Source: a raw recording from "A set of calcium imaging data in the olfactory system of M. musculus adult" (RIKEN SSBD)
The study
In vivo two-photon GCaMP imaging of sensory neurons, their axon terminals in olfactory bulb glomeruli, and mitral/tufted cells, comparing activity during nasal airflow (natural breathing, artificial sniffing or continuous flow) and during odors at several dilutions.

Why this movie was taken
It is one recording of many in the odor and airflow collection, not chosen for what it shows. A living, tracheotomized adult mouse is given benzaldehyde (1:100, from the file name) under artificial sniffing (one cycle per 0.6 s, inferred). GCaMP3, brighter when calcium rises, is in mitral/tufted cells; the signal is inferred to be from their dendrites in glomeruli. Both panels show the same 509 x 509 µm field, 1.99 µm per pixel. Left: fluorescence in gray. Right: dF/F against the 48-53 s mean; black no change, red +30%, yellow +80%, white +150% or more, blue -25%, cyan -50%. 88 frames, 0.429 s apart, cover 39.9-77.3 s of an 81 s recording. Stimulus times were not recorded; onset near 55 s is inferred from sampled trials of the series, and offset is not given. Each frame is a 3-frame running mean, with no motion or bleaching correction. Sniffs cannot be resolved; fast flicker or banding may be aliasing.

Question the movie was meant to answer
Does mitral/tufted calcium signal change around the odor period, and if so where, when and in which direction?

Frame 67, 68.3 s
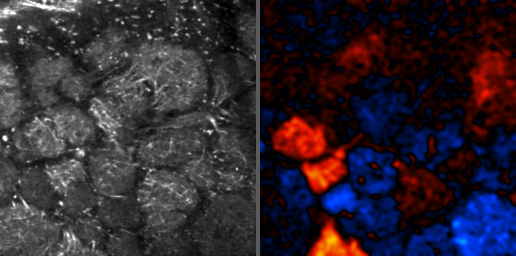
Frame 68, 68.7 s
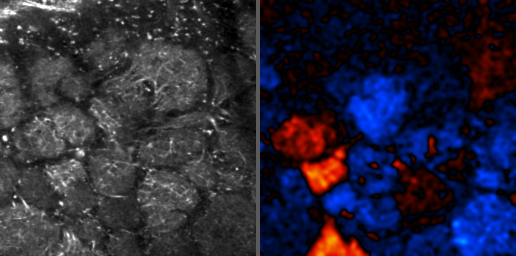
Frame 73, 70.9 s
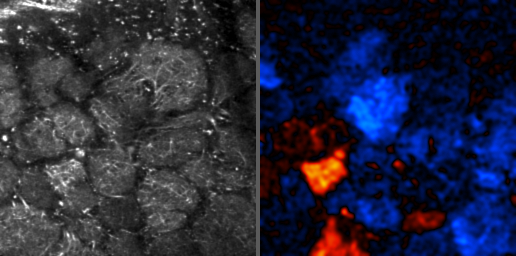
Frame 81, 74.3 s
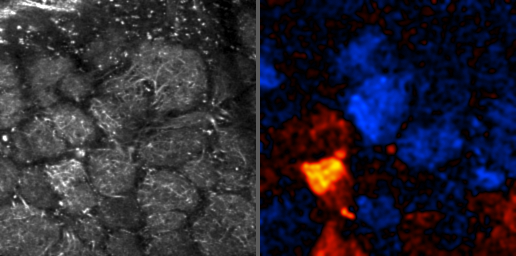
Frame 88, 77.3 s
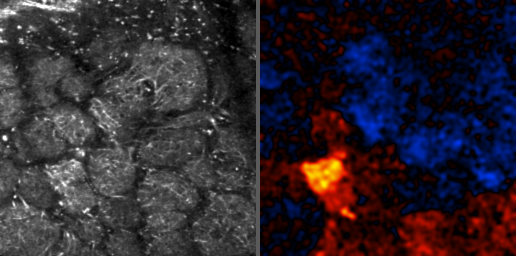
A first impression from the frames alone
Deep suppression that begins only after odor, in a tuft that was not clearly suppressed during odor. Seen: the central tuft is weakly above reference through most of the odor, slips to about -5% at 68.3 s, then falls to about -21% at 68.7 s and -25 to -28% until about 72 s. It is the deepest deficit in the movie. The close-up shows the deepest part as a diagonal band overlying the bright process bundle, which also dims in the fluorescence panel. Inference: this tuft has high tonic, airflow-driven calcium, and something at offset removes it: inhibition from off-responding glomeruli, loss of a weak odor drive that masked building inhibition, or sensory neurons less responsive to airflow afterwards. Onset about 1 s after the main collapse favours a secondary network event, although frame averaging limits this.

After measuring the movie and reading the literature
Glomerulus goes quiet only after the odor ends
In both available recordings of one mouse olfactory bulb field, a cluster of output-neuron dendrites stayed slightly above its resting level during a smell, then dropped to roughly two-thirds of rest about a second after the strongest responses began to collapse, and was still recovering when the clip ended.

What cannot be tested comes first: there are no blank trials, other odors, terminal recordings or stimulus traces, so the cause of this event and its dependence on benzaldehyde remain open.

Most glomeruli in this field brighten during benzaldehyde and a few dim. One central tuft of mitral/tufted dendrites stays slightly above rest during the odor (+8%), falls afterwards to a deficit of about a third, and is still climbing back when the clip ends. The observation is confirmed and recurs in 2 of 2 trials (+11.5%, then -36%, in the second). The deficit stops at the tuft's borders, the large neighbour barely changes, and the field hardly moves. Frame averaging, gamma and smoothing could not produce a sustained drop of this size.

Parts of the first description do not hold. The drop involves the whole tuft rather than the bright bundle. A right-edge area is as deep or deeper in the second trial. The late onset is shared: tuft tiles are half-way down 0.7-0.8 s after the median strongly excited tile, but 4 of 39 and 4 of 33 of those tiles are as late, and weakly excited tiles trail by only 0.3 s or less. So the lag permits a secondary network event but gives little support for one, since odor may simply clear at different times.

The claim that the tuft is driven by airflow fares better. A sniff every 0.6 s should appear at this frame rate as a 0.66 Hz ripple, and the tuft shows it before, during and after odor. Afterwards it falls to 0.60 and 0.45 of its pre-odor size, well outside 20 comparison windows (0.84-1.12) and an injected-ripple test. Sniffing had not stopped, because the ripple grows elsewhere. Yet about half of near-baseline tiles (26 of 46, 26 of 51) also lose ripple, so this is not a mark of suppression alone. A phase shift seen at first depends on the exact sniff clock and vanishes at 0.666 Hz; only a displacement of about 50 degrees relative to near-baseline tiles survives, with exceptions.

Fatigued sensory input fits slightly better than bulbar inhibition. The nearest opened paper finds mitral/tufted suppression mirrored in glutamate input, and habituation has been placed largely in the periphery; older work argues inhibited glomerular signals are postsynaptic. What is left as new is suppression beginning only after odor in a weakly excited glomerulus. The source paper was not found, and a closely related afterimage paper could not be read. I therefore score this as a reproducible new case of a known kind.

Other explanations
1. Reduced sensory input after odor (receptor neurons adapted and less responsive to airflow), unmasked as odor clears. About 0.40. For: whole tuft scales together; ripple shrinks; ripple loss is widespread; published habituation is largely peripheral (PMC4585128) and mitral/tufted suppression usually tracks glutamate input (PMC8059884). Against: no terminal imaging; the lag would need slower odor loss here, although many weakly excited tiles share it.
2. Inhibition from bulb circuits, including off-responders. About 0.35. For: off-responders half-rise 0.5-1.1 s before the tuft half-falls in both trials. Against: pre-odor correlations with off-responders are -0.30 to +0.22 and inconsistent; the off-responder at (60,178) stays high while the tuft recovers.
3. Inhibition built up during odor and masked by odor drive, or intrinsic afterhyperpolarisation. About 0.20. For: tuft signal declines through odor; strongly excited glomeruli also undershoot (about -5 to -31%). Against: the tuft's undershoot usually exceeds that of much more strongly excited glomeruli.
4. Artefact. About 0.05. Against drift, focus, bleaching: checks. Background falls -3 to -9%, so a global component may add a few points.

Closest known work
Nearest opened: PMC8059884. Same: mitral/tufted calcium suppression in glomeruli, nearly always with suppressed glutamate input. Differs: suppression measured during odor and up to 0.5 s after; no delayed post-odor drop in the passages read. What is left as new: suppression that starts only after odor, in a glomerulus slightly excited during it, together with a smaller airflow-locked ripple.
PMC4585128 (opened): 30 s odor reduces later odor responses for minutes; title attributes it to peripheral input. Differs: odor pulses, not airflow baseline.
PMC3578271 (opened): OFF and INHIBITED juxtaglomerular cells and inhibited glomerular neuropil, argued postsynaptic. Differs: inhibition is during odor, often ending at offset.
PMC4219419 (opened): occasional mitral off-responses, none in almost 1000 external tufted pairs. Differs: increases.
PMC11908152 (opened): suppressed glomeruli during odor.
PMC6597857 (opened): inhalation-linked suppression under artificial inhalation; phasic.
PMC3610170 (opened): apparent offset responses from sniff bursts in awake mice; here sniffing is imposed.
PMC7335155 (opened): receptor-neuron antagonism and inhibitory responses.
PMC3761593 (Patterson 2013, odor afterimage): not in the open collection, unread; may contain this response type.

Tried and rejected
- Drift or focus: at most 0.25 px; neighbours stable.
- Artificial sniffing ending: rejected, ripple persists in the tuft and grows elsewhere.
- Bundle-specific event: rejected, the whole tuft scales together.
- A delay of about 100 ms within the sniff: withdrawn; the value changes from -52/-68 to about zero with a 0.007 Hz change in the assumed ripple frequency.
- A lag unique to the tuft: withdrawn; weakly excited tiles and 8 of 72 strongly excited tiles are similarly late or nearly so.
- Undoing the 3-frame mean: too noisy to time single frames.
- Pre-odor coupling to off-responders: no consistent relation.
- Processing: a 3-frame mean blurs timing by about one frame either side and cannot make a sustained drop; it cuts the ripple to 0.19 equally in all periods. The gray panel is 8-bit, gamma-coded and smoothed. The excerpt ends before full recovery and stimulus times are unknown.

